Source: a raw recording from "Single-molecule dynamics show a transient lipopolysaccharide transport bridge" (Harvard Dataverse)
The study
The authors label one Lpt subunit (LptA, B, C, D or E) per recording and film it in bacteria, inferred to be live Escherichia coli. By general knowledge these proteins carry LPS from the inner to the outer membrane.

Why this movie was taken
One of several recordings of labelled LptA, a periplasmic subunit, in cells carrying arabinose-inducible extra wild-type LptC, with or without arabinose. This one is induced (concentration unknown). Yellow to white: LptA (tag and dye unknown) in TIRF, which lights only the cell side next to the coverslip. Blue: cell bodies from one inverted phase-contrast still taken about 18 s earlier and repeated in every frame, so it cannot show change and may be offset. 150 frames, 0.10 s apart, 0 to 15.2 s, the start of a 51 s recording; no stimulus recorded during it. The view is a spot-rich 30.7 µm crop, 0.080 µm per pixel, smoothed and background-subtracted, with its own fixed contrast and no bleach or drift correction; brightness and spot counts cannot be compared between movies. Spots may also vanish by bleaching, blinking or leaving the lit zone; some may be dye on the glass.

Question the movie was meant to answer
Where are LptA spots in cells induced for extra LptC, and how, if at all, do they move or persist?

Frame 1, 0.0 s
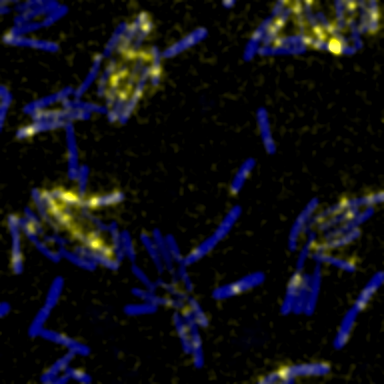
*E. coli* builds its outer leaflet from LPS made at the inner membrane. From other work, the ABC transporter LptB2FG uses ATP to extract LPS and pass it through membrane-anchored LptC to LptA, whose joined β-jellyroll domains form a periplasmic bridge to LptD/E in the outer membrane. LptA held in a bridge should be slow or nearly fixed, because its far end is tied to an outer membrane whose proteins barely diffuse. Unbound LptA should cross the narrow periplasm fast enough to blur at this frame interval. Extra LptC could supply additional docking sites, but LptC without a transporter might instead hold LptA on a mobile inner-membrane anchor. Following spots over seconds probes these possibilities.

At the start, LptA is unevenly detected among the cells: several packed microcolonies carry many spots over a hazier signal, while many neighbouring and isolated rods show one faint spot or almost none. Spots occur along cell sides as well as near ends, with no consistent preference for poles or midcell. The haze may be mobile LptA, crowded unresolved molecules or out-of-focus light. The exceptionally bright spot at one microcolony's edge probably holds many labels, or is dye on the glass. A single frame cannot distinguish bound from moving LptA.

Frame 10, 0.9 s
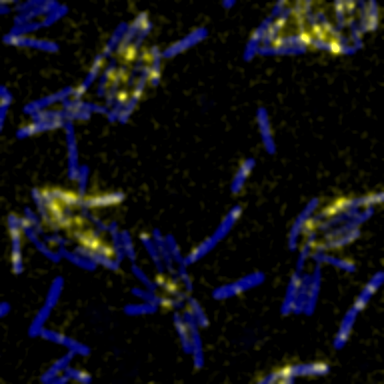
LptA seems to be in at least two states, with some molecules held in place and others moving or only briefly detectable. In the left-hand upper microcolony, a spot near its lower end and another along its flank stay at nearly the same sites from 0.2 to 0.9 s. A freely diffusing periplasmic protein would have spread along the cell by then, and many inner-membrane proteins would have drifted several tenths of a micrometre. Attachment to a bridge fixed at the outer membrane therefore fits, though under a second is too short to prove it.

Elsewhere the pattern changes within a few frames. A bright rod beside the left microcolony loses its distinct spot by 0.2 s but keeps an even glow, probably mobile or crowded LptA. Spots come and go in sparse rods, and several appear in the centre of the rosette of cells by 0.9 s. Binding and release could do this, as could diffusion, blinking or bleaching. The brightest spot dims in place, suggesting several labels bleaching; dye on the glass remains possible.

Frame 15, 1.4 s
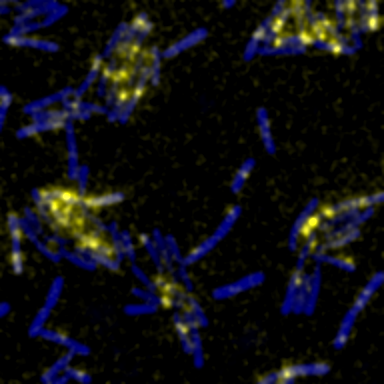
LptA continues to show both behaviours, now clearest as a contrast between cells. In the right-hand microcolony, the paired bright patch along the upper flank fades into a diffuse band by 1.3 s, while signal at the flank's left end rises at 1.2 s, weakens, and is brightest at 1.4 s. These sites lie about 2 µm apart. Unbound periplasmic LptA could cover that distance in half a second, but most membrane-anchored proteins would not. It should also blur within a frame, so the compact spots are probably brief captures, chance crowding or blinking by different molecules, not one traceable journey.

Other LptA stays put: the spot near the lower end of the left-hand upper microcolony has now held its site for over a second, as expected of a bridge tied to the outer membrane. LptA in the small cluster of parallel rods also persists, but it wanders up to about 0.5 µm along the cell, several times the jitter of the fixed spots. A mobile anchor such as inner-membrane LptC, or two flickering labels, would explain that better than one bridge. The curved rod's polar spot holds its place, then dims by 1.4 s without visibly drifting, through release, bleaching or blinking.

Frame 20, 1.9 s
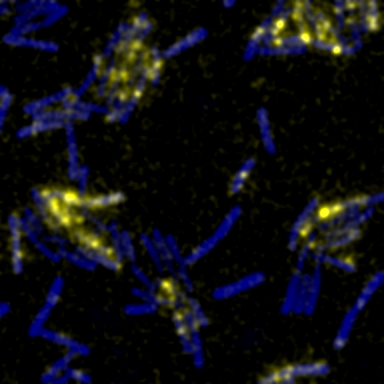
LptA keeps switching between spread-out and confined signal in the right-hand microcolony, while molecules elsewhere stay held. Along its curved upper flank, the bright left-end signal weakens into an elongated band by 1.7 s. A compact spot then appears about 1.2 µm away at 1.8 s and remains nearly in place at 1.9 s. One membrane-anchored molecule would rarely cover that distance in half a second, so mobile LptA being briefly captured at a new site is plausible. Blinking or chance overlap of several labels in this crowded cell could look the same.

Three spots in the upper-right microcolony hold their sites throughout, fitting LptA in bridges tied to the outer membrane. The wandering spot among the parallel rods is lost between 1.4 and 1.6 s. Its LptA was released, left the lit zone, or carried a dye that bleached or blinked; the disappearance alone cannot give a binding lifetime.

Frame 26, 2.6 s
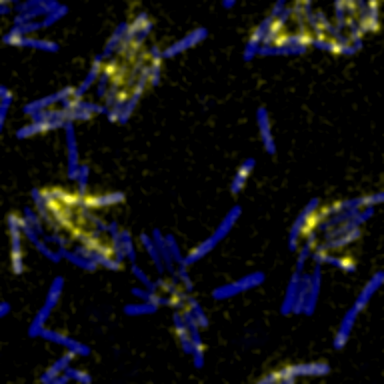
LptA becomes held in the short cell just below the right-hand microcolony's curved flank. Weak signal there since about 1.6 s gives way, between two frames at 2.4 and 2.6 s, to one of the brightest compact spots in the field, while a fainter spot appears nearly 2 µm away in the same cell. Capture of LptA fits, but two spots lighting in the same frame could also mean that this cell moved closer to the glass, into the lit zone.

On the flank, LptA again passes through compact and spread states: the compact spot shifts about 1 µm between 2.0 and 2.1 s, spreads into a band about 2 µm long by 2.3 to 2.4 s, then concentrates near the flank's lower end at 2.6 s. Several mobile molecules, briefly captured or crowded, would explain this better than one slow complex.

In the otherwise dark curved rod near the rosette, a faint spot has kept its site since 0.0 s. With so few neighbours to confuse it with, it is probably LptA in a bridge, although dye on the glass would also stay still. The parallel rods flicker back at 2.0 and 2.3 s within about 0.4 µm of the lost spot, through blinking or a refilled site.

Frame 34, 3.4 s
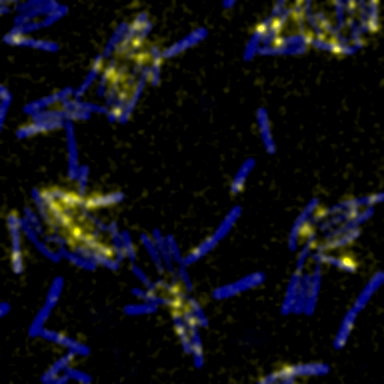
LptA shows both behaviours again, now in cells with few neighbours to confuse the reading. In the short isolated rod, the spot near midcell at 2.6 s fades over the next few frames without a visible track, and one appears nearer the opposite, lower end at 3.3 to 3.4 s, about 1.1 µm away. Unbound LptA could cross that distance within the gap, so release, fast diffusion and recapture at a new site is plausible. The first label may equally have bleached or blinked while a different one became visible. In the curved rod near the rosette, by contrast, the faint spot has held its site for all 3.4 s so far, as a bridge tied to the outer membrane should. The short cell below the right-hand microcolony likewise keeps the bright spot it gained at 2.6 s.

Along the right-hand microcolony's flank, LptA is compact at 2.7 s, elongated at 2.9 s, then weak, before a spot forms at the lower end at 3.2 to 3.3 s and already blurs by 3.4 s. Such brief confinement fits short captures of a mobile pool better than stable bridges.

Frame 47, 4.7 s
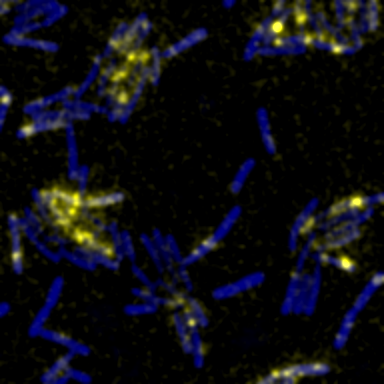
LptA is captured and lost within a few frames, while other molecules stay where they were. In the sparse end rod of the left cluster, LptA held near mid-cell since about 2.4 s disappears between 4.2 and 4.3 s, and a spot appears near the cell end, 1.2 µm away, at 4.4 s. Release, fast periplasmic diffusion and recapture would produce this hand-over; one label vanishing as another lights up is the alternative.

In the left-hand upper microcolony, a spot near its bottom edge, present since about 2 s, is lost after 4.6 s. The older site about 1.5 µm further up, occupied since the start, had weakened from about 2.7 s and is bright again from 4.5 s, slightly before that loss. So the lost molecule did not simply move there; release, bleaching or blinking remain possible.

In the curved rod near the rosette, a second spot switches on at 4.7 s about 1.2 µm along the cell, while the faint first spot stays at its site. New LptA has arrived or a dark label lit up; the first molecule did not leave. Two lower-edge spots in the upper-right microcolony and the bright spot in the short cell persist throughout, fitting longer-lived bridges.

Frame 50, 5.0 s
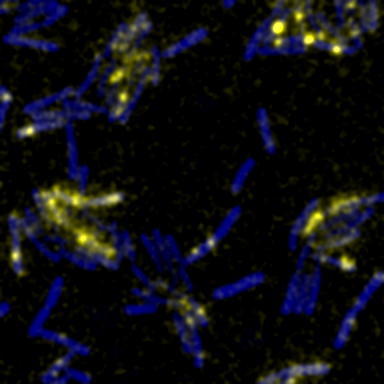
LptA again gathers and spreads within tenths of a second along the right-hand microcolony's curved flank. As the bright spot on its upper part fades at 4.8 s, LptA signal at the lower-left end sharpens from a haze, then stretches to about 1.5 µm by 5.0 s. The two sites are about 4 µm apart, so separate groups of labels are likelier than one traveller. The stretching fits mobile or briefly captured LptA rather than a stable bridge.

In the curved rod near the rosette, the new signal tightens into a spot about 1.4 µm from the faint one, which is still at its original site. At least two labelled LptA molecules are therefore visible in this cell at once.

In the upper-right microcolony, two bright spots hold their sites throughout, as bridges should. Between them, a lower-edge spot that has been in place since the start brightens at 5.0 s, through a second LptA arriving, crowding or blinking.

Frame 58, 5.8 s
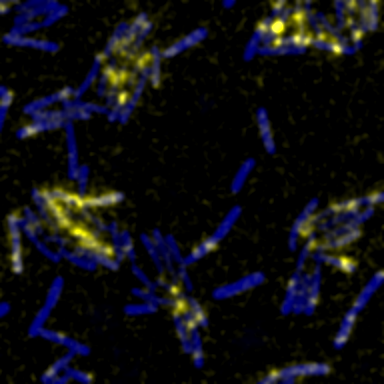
LptA along the right-hand microcolony's curved flank changes distribution on nearly every frame: the band has loosened by 5.1 s, a compact spot sits on the upper part at 5.3 s, the signal is diffuse or weak at 5.4 to 5.5 s, and spots are back at separate places by 5.7 s. This again fits a mobile pool briefly captured or crowded. Just below the flank, a short cell keeps its bright spot throughout, so LptA there is probably held.

In the curved rod near the rosette, the newer spot stays within about 0.2 µm for most of the 0.8 s while the fainter, older one keeps its site 1.4 µm away. Two separately bound LptA molecules are the simplest reading, though so short a time cannot separate a bridge from a slow anchor.

Two spots in the upper-right microcolony still hold. Between them, the lower-edge site that brightened at 5.0 s stays in place, and a neighbour about 0.7 µm away grows until the two form a weaker pair by 5.8 s, so this is a second LptA appearing rather than the first moving. Two central rosette spots emerge by 5.7 to 5.8 s, through capture or blinking.

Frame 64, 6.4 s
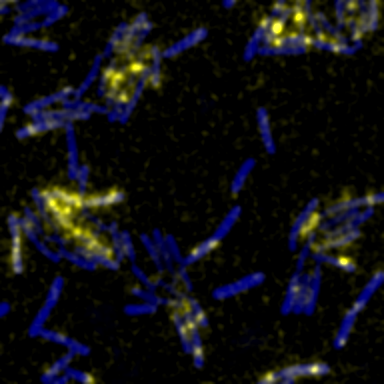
LptA in the curved rod near the rosette now shows a third behaviour, slow travel. Its newer spot slides about 0.4 µm toward the fixed one by 6.1 s and starts back by 6.4 s, remaining compact, while the fixed spot does not move. A bridge tied to the outer membrane should not slide, and unbound LptA should blur, so an inner-membrane anchor such as LptC is a plausible carrier; two labels flickering at nearby sites could imitate it.

On the right-hand microcolony's curved flank, signal peaks on the upper part at 6.0 s, is compact about 2.5 µm nearer the left end at 6.2 s, then stretches to about 2 µm by 6.4 s. Mobile, briefly captured LptA fits, though different molecules blinking would look similar. The short cell just below keeps its bright spot at nearly the same site, as LptA in a bridge should.

The two rosette spots fade by 6.0 s, so they were brief captures or blinks rather than demonstrated bridges. In the upper-right microcolony both bright spots hold, but the one at the lower edge loses roughly 40% of its brightness in a single step at about 6.4 s without moving. Several labels probably share that site, and some bleached or left.

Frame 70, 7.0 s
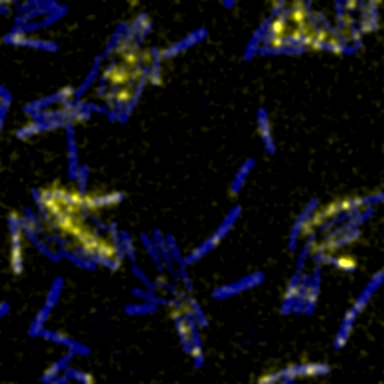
LptA held at a site now seems to gain a close neighbour. In the short cell below the right-hand microcolony's curved flank, the long-lived spot stays put but from about 6.7 s becomes brighter and elongated along the cell. A second LptA molecule binding or lighting up beside it fits better than the whole spot moving, though limited movement is possible.

In the curved rod near the rosette, the slowly travelling spot passes its earlier site at 6.5 s and lies about 0.5 µm beyond it by 7.0 s, now moving away from the fixed spot. Compact, continuous movement at this pace is what LptA riding a membrane anchor would show.

In the sparse end rod of the left cluster, a spot keeps its site from 6.4 to 6.8 s, weakens at 6.9 s and leaves only haze by 7.0 s, as release into the mobile pool, bleaching or blinking would do. The left-hand upper microcolony similarly loses its upper bright spot after 6.7 s, while its lower spot holds throughout, so neighbouring LptA molecules end their confined states independently.

Along the curved flank, LptA is compact at the left end at 6.5 s, peaks on the upper part at 6.6 s, then spreads into a long band by 7.0 s, again fitting a mobile pool.

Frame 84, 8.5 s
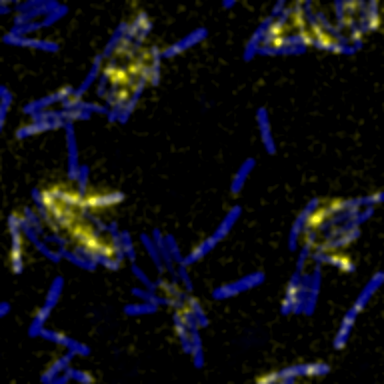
LptA's confined states are now ending or splitting at some long-held sites, while others barely change. In the short cell below the right-hand microcolony's curved flank, the bright spot extends along the cell from about 8.0 s and by 8.5 s is dimmer, with a separate second spot about 0.8 µm further in. Part of the LptA there may have slid or rebound inward, or new LptA was captured as one label was lost.

In the curved rod, the slowly travelling spot disappears after about 7.7 s. It had been visible for some 3 s and moved at roughly 0.1 µm²/s, in the range reported for single proteins diffusing in the E. coli inner membrane (PMC4276291). In the upper-right microcolony both long-held spots remain; one drops in brightness at about 8.0 s without moving, as a site losing one of several labels would.

Among the parallel rods, LptA in the left-hand rod persists from 7.5 to 8.5 s but wanders up to about 0.5 µm, so a mobile anchor is as likely as a bridge, while a neighbouring rod's spot is lost.

Along the curved flank, compact signal near the left end recurs at 7.2, 8.0 and 8.5 s at positions up to 0.9 µm apart, with only a diffuse band at 8.3 s, fitting repeated brief captures or blinking.

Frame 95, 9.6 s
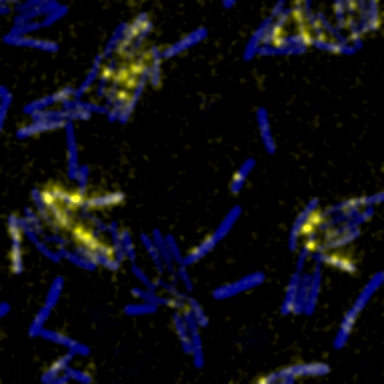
LptA accumulates at a site that was already occupied, at the lower end of the right-hand microcolony's curved flank. A weak fixed spot has been there since the start; from 8.9 s a brighter one lies within about 0.3 µm of it and stays put through 9.6 s, roughly doubling the signal. A second LptA binding beside the first would do this, as would a dark label switching on. Just before, at 8.7 s, a compact spot sits about 1.1 µm further up, but it may be a different molecule. Meanwhile, signal on the upper flank spreads, weakens, then returns as two spots.

In the short cell below the flank, two spots now about 0.9 µm apart both persist to 9.6 s, so the earlier elongation has become two separately held groups of LptA.

In the uncrowded short rod, LptA reappears between the lower end and midcell at about 8.7 s and, after a gap, brightens from 9.5 s within about 0.3 µm of that place. A held label that blinked, or a refilled site, fits. The left parallel rod's signal elongates at 8.9 s and is weak by 9.2 s, through release, bleaching or blinking. The left-hand upper microcolony's lower spot still holds.

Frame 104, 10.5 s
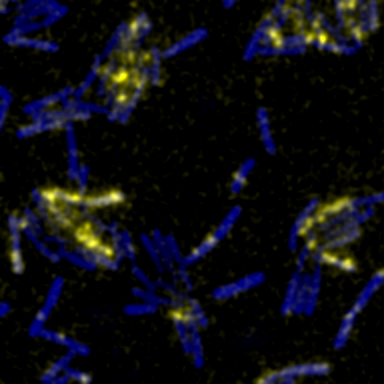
LptA's two behaviours now sit side by side at the right-hand microcolony. The brightened lower-end site stays within about 0.2 µm through 10.5 s, dimming only at the end, which strengthens the case for binding. Beside it, two compact signals on the upper flank reduce to one by 10.2 s, then give way by 10.5 s to a band several micrometres long. A mobile pool with brief captures fits, though blinking of crowded labels could contribute. In the short cell below, both held spots persist.

In the short isolated rod, the spot that brightened at 9.5 s wanders less than about 0.3 µm before dimming, so a stationary LptA explains it.

In the curved rod near the rosette, the faint spot keeps the site it has had since the start, and LptA is again visible about 1.4 µm along the cell, where the travelling spot had first appeared. A shared docking site could be refilled there, or a label has recovered from a dark state. In the left-hand upper microcolony, the lower spot loses about half its brightness at 10.0 s. LptA also gathers in the rosette from 10.4 s, too recently to tell binding from blinking.

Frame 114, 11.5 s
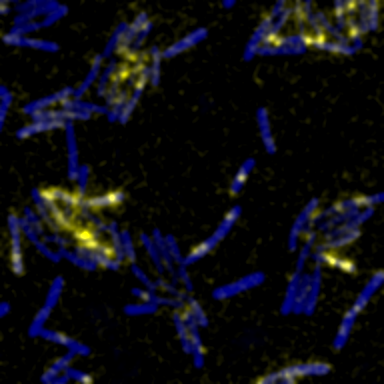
LptA's long binding episode at the lower end of the right-hand microcolony's curved flank ends. The site falls to background by 10.8 s and does not recover by 11.5 s, so both the added brightness since 8.9 s and the weak signal that had marked the place since the start are gone. Release is possible, but so are bleaching and departure from the lit zone. On the upper flank the band condenses into a compact spot at 10.7 to 10.8 s; another sits about 0.9 µm away from 11.0 to 11.3 s, then weakens, as brief captures from a mobile pool would.

In the short cell just below, LptA near the far end keeps its site throughout, and the inner spot, about 1.1 to 1.3 µm away, is as bright as its neighbour by 11.5 s. In the left-hand upper microcolony, the lower site that was bright for most of the first 10 s is weak by 11 s.

In the curved rod, the spot nearer the fixed one drifts about 0.5 µm and fades by 11.5 s, as a spot lights up 2.1 µm away near the upper end. The isolated short rod's spot nearly vanishes at 11.0 to 11.2 s, then reappears within about 0.3 µm, so either a held label blinked or its site was refilled. The rosette's gathering disperses by about 11.2 s, arguing against a stable bridge.

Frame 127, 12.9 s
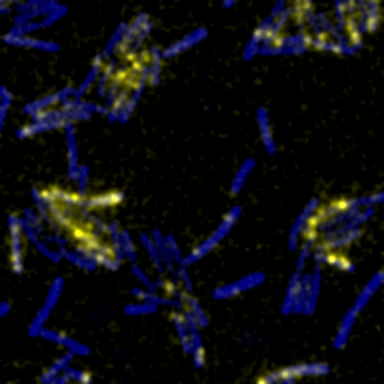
LptA's confined states persist in one cell and end in another, while the mobile pool beside them regroups. In the short cell below the right-hand microcolony's curved flank, two spots about 1.1 to 1.2 µm apart stay recognisable throughout. The inner one barely shifts and the outer one varies by about 0.3 µm, which fits two separately held groups of LptA, perhaps in bridges.

In the isolated short rod, the spot weakens at 12.2 s and is missing from 12.4 to 12.9 s, with no clear new spot in that cell. Release into a fast, blurred state, bleaching or a long blink remain possible. The nearby curved rod's upper spot holds throughout.

Along the flank, LptA gathers near the lower-left end at 11.9 s, on the upper part at 12.4 s, and at both by 12.9 s. The renewed brightness cannot be bleaching; it needs LptA arriving, concentrating or returning from a dark state. A rosette-centre spot holds from 12.2 s, still too briefly to establish a bridge.

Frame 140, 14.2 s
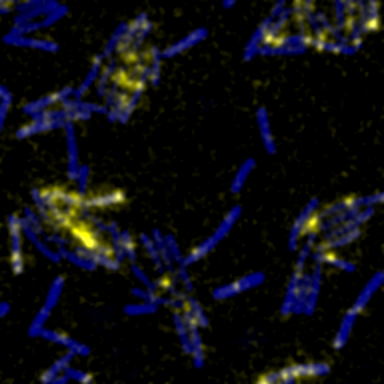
LptA's longest clearly bounded confined state ends. In the short cell below the right-hand microcolony's curved flank, the outer spot, which lit up at 2.6 s and has kept its place within a few tenths of a micrometre for over 10 s, drops to background between 13.0 and 13.1 s and returns only weakly. The inner spot stays within about 0.2 µm. Two separately held groups of LptA fit, one ending by release, bleaching or leaving the lit zone.

In the sparse rod between the rosette and the right-hand parallel rods, a mid-cell spot emerges by 13.1 s and remains within about 0.2 µm through 14.2 s, with some flicker. New capture fits, as does a bound label leaving a dark state. The rosette-centre spot has now lasted about 2 s and brightens, but it has shifted by nearly 0.5 µm, mostly in one direction, which a bridge should not do; a slow membrane anchor or overlapping labels would.

Along the flank, LptA forms a band nearly 4 µm long at 13.1 s, splits, merges again at 13.8 s and is concentrated near the lower-left end by 14.2 s, again fitting a mobile pool with brief captures.

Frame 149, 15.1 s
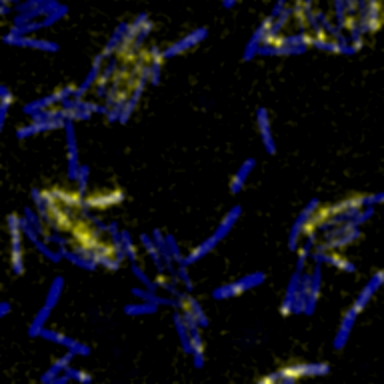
LptA again ends the interval as a confined fraction beside a rearranging pool. Along the right-hand microcolony's curved flank, a compact signal near the lower-left end at 14.5 s lengthens by 14.9 s and becomes a band of about 5 µm by 15.1 s, as mobile LptA, only briefly captured, would do.

In the left-hand parallel rod, three spots spaced along about 3 µm are visible together at 14.5 s, so they are different LptA molecules; the upper two then fade while the one near the lower end holds to 15.1 s.

The sparse rod's mid-cell spot has lasted 2 s within about 0.3 µm, strengthening the case for binding. The rosette-centre spot shifts a further 0.5 µm in the same direction, about 1 µm in all since 12.2 s, at a pace of roughly 0.05 to 0.1 µm²/s. That argues against a fixed bridge and fits LptA carried on an inner-membrane anchor, unless several labels lit up in turn. The isolated short rod, spotless at 12.9 s, regains signal near midcell, within about 0.4 µm of its earlier site, so bleaching of its only label cannot explain that loss.

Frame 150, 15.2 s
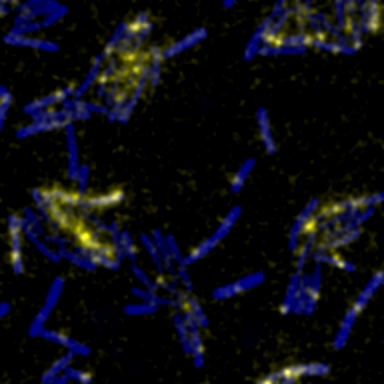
LptA switches between its spread and confined states within a single frame interval, while signal at several other sites stays put. Along the right-hand microcolony's curved flank, the roughly 5 µm band gives way to one compact spot near the lower-left end, with weaker signal left along the upper part. Periplasmic diffusion in 0.1 s would probably carry LptA only about a micrometre, so the whole band cannot simply have gathered there. Local capture or chance crowding, plus dimming elsewhere, is likelier.

The left parallel rod's lower-end spot and the sparse rod's mid-cell spot keep their sites but dim, and the right parallel rod keeps a spot that appeared at about 14.9 s. Three lower-edge spots in the upper-right microcolony and the faint spot in the curved rod are still where they were at 0.0 s, as LptA bound in bridges should be. A new bright spot near the top of the left-hand upper microcolony is a single-frame signal, so it may be flicker.

Across 15 s, LptA thus shows confinement lasting from tenths of a second to the whole recording, occasional slow travel, and a rearranging pool, but this induced recording alone cannot show what extra LptC changed.

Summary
LPS made at the inner membrane is thought to reach the outer membrane over periplasmic bridges in which LptA links LptC to LptD. LptA in a bridge should be nearly fixed, unbound LptA should blur as it diffuses, and LptA on an inner-membrane anchor alone should move slowly. Over 15.2 s, signals resembling all three appeared.

Some sites stayed occupied throughout: several lower-edge spots in the upper-right microcolony and a faint spot in the curved rod near the rosette, the latter within about 0.1 µm. The short cell below the right-hand microcolony's curved flank gained a bright spot at 2.6 s and lost it abruptly at 13.1 s. Other confined states lasted one to a few seconds and ended independently.

Slow travellers were rarer: one in the curved rod (4.7 to 7.7 s) and one at the rosette centre (12.2 to 15.2 s, about 1 µm in all).

Along the curved flank, LptA repeatedly gathered and spread within tenths of a second, from a roughly 5 µm band at 15.1 s to a compact spot at 15.2 s. A mobile pool with brief captures fits best, though blinking of crowded labels could contribute. Total cell signal fell only about 10%, so bleaching alone does not explain the frequent losses and returns.

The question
Partly answered. LptA spots lie along cell sides and near ends, without clear preference for poles or midcell, and are concentrated in a few microcolonies (0.0 s). About forty sites stay above background for at least nine-tenths of the movie; all lie on or within cells and none on the surrounding glass, so stuck dye is an unlikely general explanation. In crowded cells, such a site may be refilled by different molecules. Others last for a few seconds, travel slowly at roughly 0.1 µm²/s, or shift and vanish within a few frames.

The movie does not show that confined LptA is in complete bridges, or give true lifetimes, because release was not separated from blinking, bleaching or leaving the lit zone. It cannot show what extra LptC changed. In two uninduced recordings from the same set a larger share of the spot pattern stays in place (about 0.55 to 0.6, against 0.45 to 0.5 here and in another induced one, leaving out the brightest cells). That would fit extra LptC enlarging the mobile fraction, but the recordings differ in crowding and labelling. Tracks from matched recordings with bleach correction are needed.

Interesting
1. LptA signal returns to earlier sites. The sparse rod's mid-cell spot is present for the first half second, absent until about 13 s, and back within about 0.2 µm to 15.2 s. A lasting LptD/E dock could be refilled, or one label blinked. Low confidence; co-image LptD and measure the dye's dark times in fixed cells.

2. LptA labelling differs sharply between adjacent cells, notably in the left microcolony. The pattern is moderately certain in this selected crop, its cause unknown: expression, dye entry, envelope damage or TIRF contact. A uniform co-expressed marker, viability dye and total-LptA stain would separate these. Measuring LptC per cell would show whether uneven induction matters.

3. Some compact LptA travels slowly instead of staying fixed: the curved rod's second spot and the rosette-centre spot spread with time, while the fixed spot in the same curved rod does not. The rate, roughly 0.05 to 0.15 µm²/s, lies in the range reported for single inner-membrane proteins (PMC4276291). LptA on LptC without a completed bridge could do this, as could labels lighting in turn. Low to moderate confidence; two-colour LptA–LptC tracking at sparse labelling, with an LptA mutant unable to join LptD, would test it.

